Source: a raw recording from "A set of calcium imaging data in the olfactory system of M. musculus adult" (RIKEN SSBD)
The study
Two-photon GCaMP imaging in living adult mice, at several levels from sensory neurons to mitral/tufted (M/T) cells, comparing activity during nasal airflow and during odors at several dilutions.

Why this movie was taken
It is one trial of a concentration series in one tracheotomized mouse; the series also includes a blank, other 'Pna' dilutions and octylamine. Here the odor is 'Pna' (probably phenethylamine) at 1:900, both read from the file label. GCaMP3 reports calcium in M/T cells of the olfactory bulb, inferred to be dendrites in glomeruli. Artificial sniffing runs at one cycle per 0.6 s (inferred). Both panels show the same 509 x 24 µm strip. Top: fluorescence in gray. Bottom: dF/F against the mean of 48-53 s; black no change, red +30%, yellow +80%, white +150% or more, blue -25%, cyan -50%. Frames are 0.106 s apart, each the mean of 3 scans, covering 48.0-69.8 s of a 73 s recording. Stimulus times are not recorded; odor onset at about 55 s is inferred from sampled trials of the series. The strip is blurred for dF/F and not corrected for motion or bleaching.

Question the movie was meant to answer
Does M/T calcium change along the strip during this odor trial, and if so where, when, in which direction, and with any relation to the sniff cycle?

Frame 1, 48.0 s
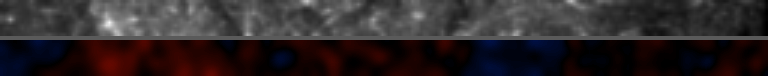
Mitral and tufted (M/T) cells are the olfactory bulb's output neurons, and the textured neuropil in this strip is probably their GCaMP3-filled dendritic tufts. In a glomerulus, axons of sensory neurons sharing one odorant receptor release glutamate onto these tufts. Depolarization and spikes then admit calcium, while periglomerular and granule interneurons restrain the cells, so an odor can raise or lower tuft calcium. At about 509 µm long, the strip could cross several glomeruli, though their borders are not clear here. Artificial sniffing, about one cycle per 0.6 s, delivers air in pulses; in other work airflow alone can drive sensory neurons, some of which are mechanosensitive. The trial asks what 'Pna' at 1:900, probably phenethylamine, adds to that drive. In other studies such amines strongly activate glomeruli of trace amine-associated receptors in the dorsal bulb.

The tufts are now at baseline, about 7 s before the inferred odor onset. Calcium sits modestly above its 48–53 s mean in the brightest neuropil, roughly 60–150 µm along the strip, and slightly below it at the near end and around 310–375 µm. These weak, patchy differences could be sniff-locked or spontaneous activity, noise or slight tissue movement; one frame cannot separate them.

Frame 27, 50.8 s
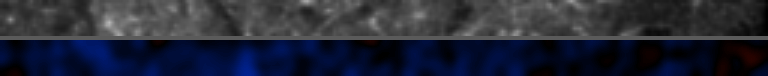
The M/T tufts are still before the inferred odor onset, but their calcium rises and falls once per artificial sniff over the first 300 µm or so of the strip. In tufts at 60–290 µm the highs come at about 48.1, 48.7, 49.3, 49.9 and 50.5 s with lows midway between, so the present dip is simply the next trough. The spacing matches the inferred 0.6 s cycle, and the swings are about 5–10% either side of the mean. The blank trial shows the same rhythm, which fits airflow-driven glutamate release that lifts tuft calcium and then lets it fall; in other studies airflow alone excites sensory axons in about half of glomeruli [PMC13116878].

The tufts brighten in proportion to their resting brightness while sideways movement stays below about 0.4 µm, which favours calcium over lateral tissue shift; a small rhythmic focus change cannot be excluded. Tufts at 0–50 µm swing by only about 3%, and the far end by about 1%, perhaps because its airflow drive is weaker or its dim signal hides it. A narrow bright process near 165 µm swings slightly more than its neighbours.

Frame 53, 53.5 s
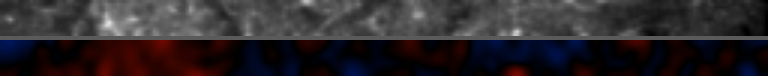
M/T tufts are still in the inferred pre-odor period, and their calcium keeps cycling with the artificial sniff without a lasting shift. Tufts at 60–150 µm peak at about 51.1, 51.7, 52.2, 52.9 s and now, and bottom midway between. Those at 160–290 µm share the rhythm and on average lead by only about 0.02 s, less than one sample; the roughly 0.1 s lead they show at 52.1 s belongs to single cycles. These tufts are therefore essentially in step, and nothing suggests a wave travelling along the strip.

The domains differ mainly in how strongly they follow. Tufts at 300–410 µm swing by only about 2%, and through the lows from 51.4 to 52.6 s they stay near or slightly above mean. Tufts nearest the start of the strip also swing less than those at 60–150 µm. The change in swing size lies near a darker gap around 300 µm, possibly a glomerular border, so neighbouring glomeruli may receive different amounts of airflow drive, as their different receptors would allow. Uniform tissue movement explains this less easily.

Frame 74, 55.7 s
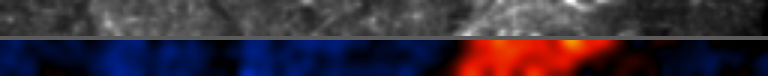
The odor response has probably begun: the M/T tufts of one glomerulus, between about 300 and 410 µm, are suddenly flooded with calcium. They sit near their mean until 55.6 s, then reach roughly +25–40% across most of the domain by 55.7 s, far beyond any earlier swing. Their texture brightens in place, so tissue movement is unlikely, and the blank trial shows no such rise, which makes airflow alone an unlikely cause. This abrupt, shared rise, shortly after the inferred onset, is what odor-driven sensory axons releasing glutamate onto a common tuft would produce, probably with dendritic spikes and M/T coupling helping to recruit it. One pulse of odorized air could suffice, but a sniff relation is not yet shown.

The sharp near edge follows the dark gap at 300 µm, strengthening its reading as a glomerular border; a second gap near 150 µm remains untested. Tufts before 300 µm are about 5–10% below mean. They passed their usual high at 55.3 s and are in the expected sniff trough, only slightly deeper than before, so lateral inhibition is not yet needed to explain them.

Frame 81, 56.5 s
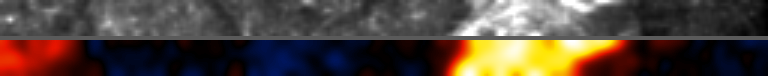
The activated glomerulus adds a second load of calcium on top of the first, and another glomerulus joins it. The M/T tufts at 300–415 µm climb to about +50–75% by 55.9 s, sag slightly by 56.2 s, then step to about +90–130% by 56.5 s. Peaks about 0.55 s apart fit one glutamate volley per artificial sniff, each adding to calcium not yet cleared; two peaks make this only tentative.

Tufts at 0–55 µm go from slightly below mean to weakly positive by 56.2 s, then reach about +20–30% with the second step. Their sensory neurons probably bind this odor less strongly or need more time to reach threshold. A small part may be airflow: in the blank trial these tufts also rise, by about 6% on average, from about 55.1 s. Their sharp edge at the dark gap near 55 µm suggests a glomerular border.

Tufts between the two keep pulsing but from a lower level. At 60–150 µm the lows reach about −11 to −13% at 55.6 and 56.2 s, the high between them only about −5%, and the sniff average is about 6–9% below mean, while the blank stays near or above it. Early suppression, by lateral inhibition or reduced sensory drive, is therefore likelier than an airflow trough alone.

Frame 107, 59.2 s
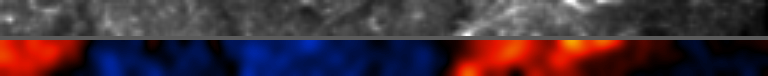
The two responding glomeruli now pulse with each presumed sniff but follow different slow courses: tufts at 300–415 µm lose calcium while those at 0–55 µm keep theirs. Averaged over its tufts, the stronger glomerulus peaks near +90% at 56.5 s, then near +75, +65, +55 and +45% at 57.0, 57.7, 58.3 and 58.9 s, and is now in a trough near +25%. Peaks about 0.6 s apart show sniff-locked glutamate release whose effect weakens with each cycle. Loss of odor alone would not readily explain both courses, so the stronger input probably adapts, through receptor fatigue or presynaptic inhibition of its axons; in other work, habituation after a 30 s odor lay mainly in the sensory neurons [PMC4585128].

The near glomerulus holds peaks of about +25% until 57.8 s, then reaches about +35–40% at 58.3 and 59.0 s. Its peaks trail the stronger glomerulus by roughly 0.1 s.

Tufts at 160–290 µm still pulse but scarcely exceed mean, averaging about 6% below it while the blank averages slightly above. Sustained suppression, perhaps lateral inhibition or reduced sensory drive, is likely here. Tufts at 60–150 µm now average near mean, so their early suppression has eased.

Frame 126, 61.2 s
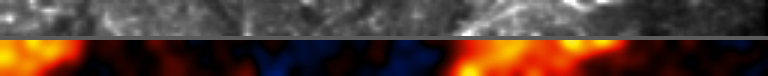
The M/T tufts of both responding glomeruli are still driven once per artificial sniff. At 300–415 µm, calcium averaged over the tufts peaks at about +38–44% at 59.6, 60.1, 60.7 and now, and falls to about +20–25% between. The 59.2 s low was therefore partly a sniff trough, and because successive peaks no longer shrink, adaptation has probably levelled off.

Tufts at 0–55 µm instead build, their core peaking at about +50% at 59.7 s, +45% at 60.2 s and +56% at 60.8 s, and near +56% and still climbing now. Their receptors probably gain drive as odor accumulates in the mucus. Each of their peaks comes about 0.1 s after that of the stronger glomerulus, which also points to a slower or later sniff phase.

Tufts at 160–290 µm dip and recover nearly in step with the stronger glomerulus, yet even their highs stay slightly below mean and their average is about −6%. This is sustained suppression with airflow pulses riding on it; bleaching is a poor explanation, since the blank stays near mean at this time. Tufts at 60–150 µm average only about 2–3% below mean, as in the blank, so they show no clear suppression now.

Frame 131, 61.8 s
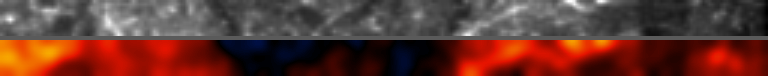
Two further M/T tuft groups are recruited late, about 6 s after the odor response began. Tufts at 60–150 µm sit just below mean at 61.5 s, then climb within about 0.2 s to roughly +20–25%. The far end, at about 455–509 µm, reaches about +15–20% almost simultaneously. Their texture brightens in place, arguing against movement. The rise stops sharply near 150 µm, strengthening that dark gap as a glomerular border. An odor-offset response is now the likeliest reading: at 1:2700, 1:8100 and with octylamine the far end gives the same pulse about 5.8–5.9 s after the stronger glomerulus responds, although that onset itself shifts between trials. Other work describes neurons around glomeruli that fire at odor offset [PMC3578271]. The blank shows only brief far-end blips of about 7% near 55.1 and 61.0 s, so an airflow change at the switch may add a little.

The stronger glomerulus falls from 61.2 to 61.5 s and its next pulse reaches only about +26%, so its drive is failing. Tufts at 0–55 µm peak near 61.4 s and fall until about 61.7 s, again about 0.1 s later. Tufts at 160–290 µm dip to about −8%, then reach mean, as if their suppression is beginning to lift.

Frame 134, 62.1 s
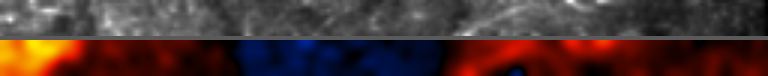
The M/T tufts of most glomeruli are now losing calcium together between presumed sniffs, while those at 0–55 µm still gain it. Tufts at 60–150 µm hold about +22% until 61.9 s, then fall to about +8% by 62.1 s. The far end also fades, the stronger glomerulus drops to an average of about +15%, and tufts at 160–290 µm go from near mean to about −5%. The newly recruited groups thus gave a brief pulse, probably one sniff-locked glutamate volley, so "recruited late" needs a repeat on later cycles.

The stronger glomerulus last peaked near 61.2 s and again at about 61.8–61.9 s, one presumed cycle apart, the second much smaller. The core of the 0–55 µm group instead climbs from about +50% to +60%, peaking at about 62.0 s, a lag of 0.1–0.2 s that suggests slower or later receptor drive. This opposite change argues against strip-wide movement or illumination change. The quick fall elsewhere needs no focus shift, because calcium leaves GCaMP3 with a half-time near 0.13 s at body temperature in vitro [PMC4630588].

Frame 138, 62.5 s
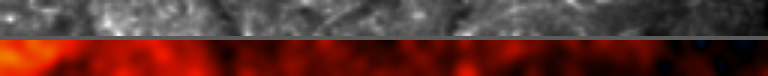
The M/T tufts outside the two main responders take the next pulse, while the stronger glomerulus largely misses it. Tufts at 60–150 µm bottom out near mean at 62.2 s, then climb to about +20–25% by 62.4–62.5 s, one presumed sniff cycle after their last high. This repeat supports sniff-locked recruitment there; the far end instead fades to near mean, so its pulse has not recurred.

Tufts at 160–290 µm swing from about −6% to +11% within roughly 0.3 s, their first high clearly above mean since the odor response began. Their sniff average has moved from about −6% to about +5%, so airflow drive is probably unmasked as lateral inhibition eases, or the end of the odor excites them; bleaching is a poor explanation.

The stronger glomerulus sinks to about +10% and barely rebounds, and the core of the 0–55 µm group falls from about +60% to +40%. Odor is probably waning, which would suit an offset response a few sniffs ago; further adaptation of the stronger input is less needed.

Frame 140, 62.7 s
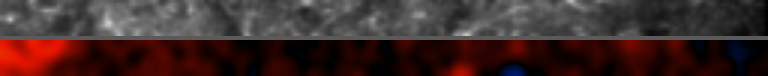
The M/T tufts of every domain with raised calcium now lose it together as a sniff pulse ends. Tufts at 60–150 µm fall from about +23% to +7% within 0.2 s, and those at 160–290 µm return from about +11% to near mean. Both were also falling at 62.1 s, one presumed cycle earlier, so this fits the same sniff trough.

Tufts at 0–55 µm break the pattern: their core was rising to about +60% at that earlier phase, but now sinks from about +40% to +25% after only a slight shoulder at 62.5 s. The stronger glomerulus is within about 10% of mean over most of its extent, below its earlier troughs. Both main responders losing drive favours waning odor over adaptation confined to the stronger input, and fits the far-end pulse about 1 s ago as a mark of odor offset, though a delayed pulse in the near glomerulus remains possible.

A small drop near 340 µm, confined to the strip's edge, is more likely tissue shift than local inhibition.

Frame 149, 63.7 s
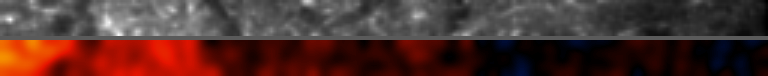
The M/T tufts of the near glomerulus, at 0–55 µm, are driven again, while the stronger glomerulus shows little response. The near core rises from about +20% at 62.8 s to +45% at 63.2 s and then stays near +40%, so the weak pulse at 62.5 s was only a brief lapse. If the odor has ended, as the far-end pulse suggests, this persistence would mean odorant still clearing from its receptors, slow receptor shut-off or an offset response; the movie cannot separate these.

Tufts at 60–150 µm peak at 63.1 s, sink near mean at 63.4 s and reach about +24% now. Tufts at 160–290 µm follow weakly, from about +10% to slightly below mean and back. With the 62.4–62.5 s highs, these peaks lie about 0.6 s apart, which strengthens sniff-locked drive. The near glomerulus peaks about 0.1 s after them at 63.2 s.

The stronger glomerulus shows no clear pulse and dips slightly below mean at 63.4–63.5 s. Its large response has lasted about 6 s, as at the two weaker dilutions, so odor removal is the simplest cause; adaptation or a higher threshold than its neighbour could have hastened the end. The far end's pulse has not recurred.

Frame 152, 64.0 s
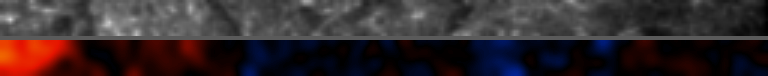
The M/T tufts between the two main responders sink into another sniff trough, and the near glomerulus follows late. Tufts at 60–150 µm fall steadily from about +24% to +5%, while those at 160–290 µm slip from about +8% to slightly below mean. This low comes about 0.6–0.7 s after the one at 63.4 s and continues the series from 62.2 and 62.8 s, so glutamate release there probably still follows the artificial sniff.

The core of the 0–55 µm group holds about +40% until 63.9 s, then eases to about +32%. Its fall begins 0.1–0.2 s after its neighbours', which again supports a later sniff phase or slower receptor drive.

In the stronger glomerulus, tufts nearest its 300 µm border dip to about −5%, deeper only in small patches, as the others fall. A similar small dip at 63.4–63.5 s suggests that weak airflow cycling persists there without clear odor pulses, on a baseline perhaps lowered slightly by inhibition or bleaching.

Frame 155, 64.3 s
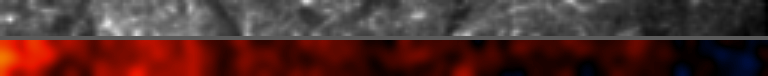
The M/T tufts across most of the strip take another calcium pulse, now including the stronger glomerulus. Tufts at 60–150 µm climb from about +5% to +20%, about 0.6 s after their 63.7 s high, extending the sniff-locked series. Those at 160–290 µm rise from slightly below mean to about +9%, most of it by 64.2 s.

In the stronger glomerulus, tufts go from slightly below mean to about +5% and peak at the same time as their neighbours. This weak rise shows that its large odor response has gone but some sniff drive remains, much as before the odor. The return above mean also makes bleaching or steady inhibition less likely. The far end does not rise, which makes a strip-wide focus shift less likely.

The core of the 0–55 µm group eases to about +26% by 64.2 s while the others rise, and only then begins to recover, again late, consistent with slower or later receptor drive.

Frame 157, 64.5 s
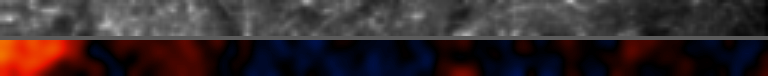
The M/T tufts between the near glomerulus and the far end lose their last sniff pulse, while those of the near glomerulus gain calcium. Tufts at 60–150 µm fall from about +19% to +5%, and those at 160–290 µm from about +9% to slightly below mean. This trough comes about 0.5–0.6 s after the 64.0 s low, so glutamate release there probably still follows the airflow.

In the stronger glomerulus, tufts hold near +5% until 64.4 s, then slip to around mean. They rose with their neighbours and fell at most one sample later, too little to show a different sniff phase.

The core of the 0–55 µm group climbs from about +31% to +35%, without the gain crossing its 55 µm border. It also rose against a similar trough at 62.1 s, so a later sniff phase remains likely, although reciprocal inhibition is possible. The opposite changes argue against a uniform focus shift, and the rapid fall elsewhere is within what GCaMP3 can follow.

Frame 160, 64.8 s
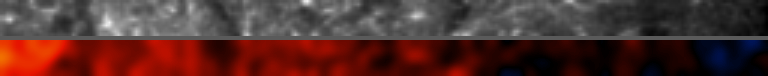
The M/T tufts from 60 to 290 µm take the next sniff pulse, and for once the middle group comes close to its neighbour. After lingering low until 64.6 s, tufts at 60–150 µm climb from near mean to about +19% within 0.2 s. Those at 160–290 µm swing from about −3% to +13%, their highest level so far. The high comes roughly 0.5–0.6 s after the 64.3 s one, extending the sniff-locked series.

These middle tufts were suppressed while the stronger glomerulus was active, so their growing pulses may be airflow drive recovering from lateral inhibition, though late odor excitation or an offset response is possible. The blank trial, where these tufts drift a few percent below mean by this time, shows no such rise in level.

The rise fades just past the 300 µm gap, where the stronger glomerulus only returns from near mean to about +5%. The odor response stopped here from the other side, which strengthens it as a glomerular border.

The core of the 0–55 µm group peaks near +39% at 64.6 s, then eases slightly as the others rise, again out of step. The far end does not rise, arguing against a strip-wide focus shift.

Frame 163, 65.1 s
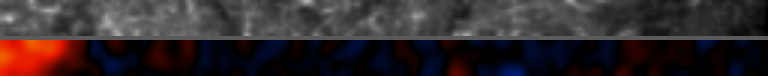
The M/T tufts between the near glomerulus and the far end drain their calcium as another sniff pulse passes, while those at 0–55 µm stay loaded. Tufts at 60–150 µm fall steadily from about +19% to near mean, and those at 160–290 µm from about +13% to slightly below it. This low follows the 64.5–64.6 s one by about 0.6 s, so the large 64.8 s pulse was probably another brief sniff-locked glutamate volley, not the start of sustained late excitation.

The stronger glomerulus goes from about +4% to slightly below mean with them, again weak.

The core of the 0–55 µm group holds about +32–35%, with only a slight ripple, while its neighbours keep falling. This plateau suggests persistent or overlapping receptor input, possibly with a later sniff phase. The sustained near signal argues against a strip-wide focus shift.

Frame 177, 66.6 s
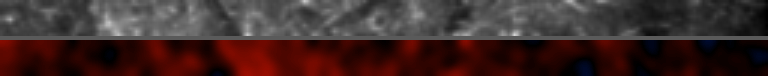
The M/T tufts of the near glomerulus, at 0–55 µm, finally lose their odor response, while airflow-like pulses continue in their neighbours. Their core still ripples out of step at first, near +25% at 65.4 s and +32% at 65.7 s, then falls to about +14% by 66.1 s, stays at about +12% at 66.4 s, and is now near +8%. With no clear rebound at the phase of the 65.1 and 65.7 s highs, glutamate drive has probably ended and calcium is clearing, through odor washout or delayed adaptation.

Tufts at 60–290 µm rise at about 65.5, 66.1 and 66.6 s and dip between, about one presumed sniff apart, so lost airflow is an unlikely cause. Those just past the 150 µm border swing from about −4% to +14%, while tufts at 60–150 µm have dropped back to highs of about +6–10%. The stronger glomerulus follows weakly and in step. The similar pulses before the odor and in the blank trial support ongoing airflow drive over a late odor response, and the far end's weak, sometimes opposite changes argue against a uniform focus shift.

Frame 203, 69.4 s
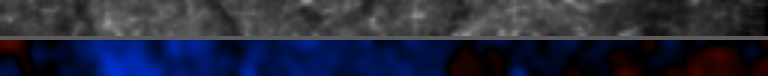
The M/T tufts have returned to pulsing much as they did before the odor, with no sustained response left. Tufts at 60–150 µm rise at about 67.3, 67.9, 68.5 and 69.0 s, one presumed sniff apart, to about +5% except for the last, which only reaches mean. Between these they sink to about −8%, and now to about −12%. Those at 160–290 µm follow more shallowly and in step. The unbroken series fits continuing airflow drive. The blank trial reaches similarly deep troughs at this time, so slow bleaching or focus drift under an unchanged rhythm explains the present low better than odor-driven inhibition.

Tufts at 0–55 µm linger near +8–10% until 67.2 s without a clear pulse, then fade to mean by 67.6 s, the last trace of their odor response. The stronger glomerulus pulses weakly with the rest, by about 2–8%; now it stays near mean and is largely spared the trough, which again stops near 300 µm.

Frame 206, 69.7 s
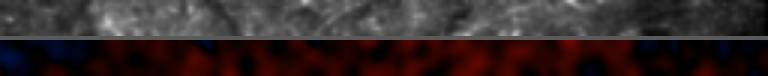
The M/T tufts end the record on another weak pulse, probably driven by airflow. Tufts at 160–290 µm go from about −8% to near mean by 69.5 s and about +4% by 69.6 s. Those at 60–150 µm start lower, at about −12%, and reach +4% now, about 0.1 s later. This high comes about two presumed cycles after 68.5 s and five after 66.7 s, extending the sniff-locked series. Return above mean also weakens bleaching as the sole reason for the 69.4 s trough, although a focus shift could exaggerate the swing.

The stronger glomerulus, spared the trough, joins weakly at about +6%, so its 300 µm border does not separate it from this shared drive. Tufts at 0–55 µm stay at or slightly below mean, with no odor response left.

Across the trial, the odor probably added large, glomerulus-specific excitation with different time courses to ongoing sniff-locked pulsing, a modest sustained suppression of tufts at 160–290 µm, and a short excitation of others when it ended.

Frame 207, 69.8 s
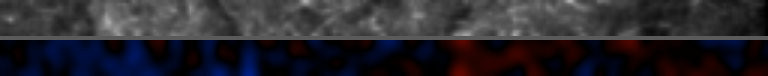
The M/T tufts between the near and stronger glomeruli begin to lose their last pulse, so the record ends on a fall. Tufts at 60–150 µm drop from about +4% to −3% in 0.1 s, while those at 160–290 µm slip from about +4% to just below mean. The next sniff trough would be due near 70.0 s, and falls of this size and speed occur in the pre-odor cycles too, so the end of one airflow-driven glutamate pulse is a sufficient explanation. The narrow process near 165 µm dims with them.

The stronger glomerulus also eases, from about +6% to +2%, staying highest just beyond its 300 µm border. It takes part in this fall as it did in the rise, consistent with the same weak sniff drive. The near glomerulus remains slightly below mean, with no odor response returning.

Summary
Mitral and tufted (M/T) cells carry olfactory bulb output. In glomeruli, sensory axons release glutamate onto their tufts, raising the calcium GCaMP3 reports, while interneurons restrain them. Before the odor, tufts at 60–290 µm rise and fall together about every 0.6 s, the artificial sniff period. At 55.7 s tufts at about 300–415 µm filled with calcium, reaching +90–130% by 56.5 s, then pulsed with each sniff to smaller peaks, near +40% from 59.6 s. Tufts at 0–55 µm joined more slowly, their core reaching about +65% at 61.4 s. Sharp edges near 55, 150 and 300 µm suggest separate glomeruli. At about 61.7 s, some 6 s after the response began, tufts at 60–150 µm and at the far end gave a pulse, probably to odor offset. The stronger response was nearly gone by 62.7 s; the near one lasted until about 66 s. Tufts at 160–290 µm averaged about 6% below mean during the strong response and pulsed above it afterwards. By 69.8 s only weak sniff pulses remained.

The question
The movie largely answers it. Large increases occur at 300–415 µm (55.7–62 s) and 0–55 µm (56–66 s), both visible at 59.2 s; only the near one remains strong at 62.7 s. Tufts at 160–290 µm are modestly suppressed (59.2 s): they average −6% while the blank stays near or slightly above mean, so bleaching or airflow alone is unlikely. Sniff coupling is well supported: the 0.6 s rhythm runs before, during and after the odor and in the blank, and sideways movement stays under about 0.4 µm. No airflow trace was recorded, however, and small focus changes could add to it. The blank lacks the large responses, which supports odor as their cause. It does show a small rise at 0–55 µm (about 6%), so airflow may contribute there.

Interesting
1. The two responders differ in time course: one is fast and fades over successive sniffs, the other slow and persistent. Their peaks are nearly the same at 1:900, 1:2700 and 1:8100, so both may be near saturation, or the delivered concentrations differ less than labelled. Receptor affinity, adaptation or presynaptic inhibition could explain the time courses. I am confident of the difference, not its cause. Measure delivered odor, test weaker dilutions, and image sensory axons and M/T tufts together.

2. Tufts at 0–55 µm peak about 0.1 s after the stronger glomerulus during the odor, and later still after it, so they can rise as neighbours fall (62.1, 64.5 s). This could mean a later sniff phase, slower receptor drive or reciprocal inhibition. Confidence in the lag is good, in its cause low. Record airflow, vary the sniff rate, and use a faster indicator.

3. The far end and tufts at 60–150 µm pulse about 6 s after the response begins (61.8 s), and the far-end pulse recurs at that delay in three other odor trials, while tufts at 160–290 µm go from suppressed to excited (64.8 s). Release from lateral inhibition or an offset response could explain both; a valve-related airflow change may add a little, since the blank far end blips by about 7%. Confidence is moderate for offset timing, low for mechanism. Vary odor duration, and block GABA receptors locally.

